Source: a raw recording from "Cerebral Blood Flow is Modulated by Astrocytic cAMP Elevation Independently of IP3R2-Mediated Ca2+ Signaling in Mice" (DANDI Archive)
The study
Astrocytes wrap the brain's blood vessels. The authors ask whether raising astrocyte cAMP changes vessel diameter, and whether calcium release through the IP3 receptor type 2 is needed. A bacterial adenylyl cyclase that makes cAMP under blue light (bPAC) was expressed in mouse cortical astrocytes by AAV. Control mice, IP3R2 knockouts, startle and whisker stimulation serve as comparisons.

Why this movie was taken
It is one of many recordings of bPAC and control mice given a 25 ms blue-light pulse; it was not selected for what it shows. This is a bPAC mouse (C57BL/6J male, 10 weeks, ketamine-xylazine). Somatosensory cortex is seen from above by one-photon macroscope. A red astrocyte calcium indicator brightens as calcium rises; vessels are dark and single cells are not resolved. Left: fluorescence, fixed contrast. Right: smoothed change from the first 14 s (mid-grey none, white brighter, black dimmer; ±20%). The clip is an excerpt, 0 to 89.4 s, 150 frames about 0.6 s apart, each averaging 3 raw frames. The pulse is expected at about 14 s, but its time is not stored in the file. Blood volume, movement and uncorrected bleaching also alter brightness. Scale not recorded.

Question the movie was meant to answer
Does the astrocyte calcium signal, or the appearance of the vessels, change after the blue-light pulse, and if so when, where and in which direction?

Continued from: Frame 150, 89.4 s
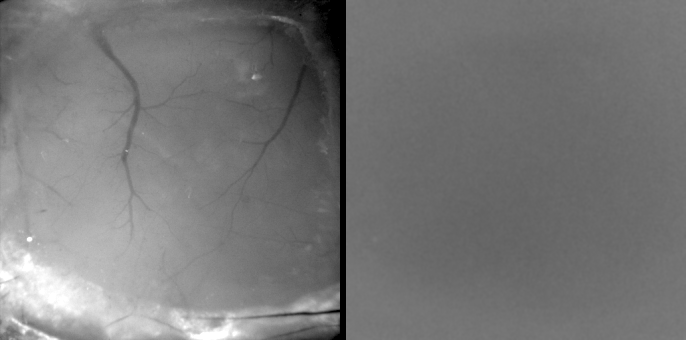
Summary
Astrocytes wrap the cortical vessels and can respond to cAMP, made here by light-driven bPAC, with changes in calcium that may alter vessel tone. From 0 to about 16 s the network was at rest apart from a very slow dimming. From about 17 s the calcium indicator brightened around the terminal branches of one large vessel tree, and more weakly over much of the cortex. Calcium probably rose in many astrocytes together: half-rise times differed by less than 1 s across the field, earliest near the centre, without a moving front. The signal peaked near 14% above baseline at about 24 s, then fell more slowly than it rose as pumps presumably outpaced release or entry, crossing baseline at about 33 s. The tissue then dimmed to roughly 3.5% below its start by about 43 s, lowest near the earlier centre, and stayed nearly level until a small, uniform step down near 78 s that was probably not biological. No second rise followed. The trunks of the surface vessels kept their width to within about 1%.

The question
Mostly. The astrocyte signal clearly changes after the expected pulse: it increases from about 17 s, is strong at 22.2 s, peaks at about 24 s and is nearly gone by 32.4 s. It is strongest around the large vessel's terminal branches. It then falls below baseline, as seen at 39.6 and 89.4 s. Three other bPAC recordings from the study, one of them from this mouse, show the same kind of transient and most are far larger, while two control mice given the pulse show no rise, only slow dimming that reaches about 3% by the end. The rise therefore depends on bPAC expression in this comparison and is not an effect of blue light alone. Calcium is its likeliest cause. The undershoot is faster and deeper than the controls' dimming at about 36-62 s, but not clearly so by the end. The vessels become slightly darker relative to the bright tissue, as expected for blood without indicator, and their trunks show no calibre change above roughly 3%. Changes in thin branches or unresolved vessels could be missed. Without a stored pulse time or a knockout here, neither the exact delay nor the need for IP3R2 can be established.

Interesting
1. An undershoot beyond ordinary drift follows the transient, then seems to shrink. Controls keep dimming while this cortex stays level from about 43 to 76 s, so a recovery may be hidden by drift. Blood filling small vessels or calcium held below rest could explain the extra dimming. I am fairly sure of the early excess, unsure of the cause. Blue light itself can dilate arterioles under ketamine-xylazine (PMC5290324), so blood needs its own control. Imaging haemoglobin absorption alongside a calcium-insensitive red protein would separate blood, calcium and bleaching.

2. The rise starts about 3 s after the expected pulse and ends by itself within about 15 s. In neurons, a current opened by cAMP peaks about 1 s after a brief flash to bPAC and halves about 10 s later (PMC8522238), so calcium here may depend on a slower step and then stop through store depletion, channel closure or desensitisation. The time course is clear; the mechanism is a guess. Recording the pulse, adding a cAMP sensor and giving paired pulses would test it.

3. Cortex toward the neighbouring tree peaked about 0.6 s after the centre and had lost less of its rise by 27.0 s. Weaker stimulation or cell coupling might delay these astrocytes. My confidence is low to moderate, because the lag is about one frame and blood volume could distort timing. Mapping time to peak while varying light dose and blocking gap junctions would help.

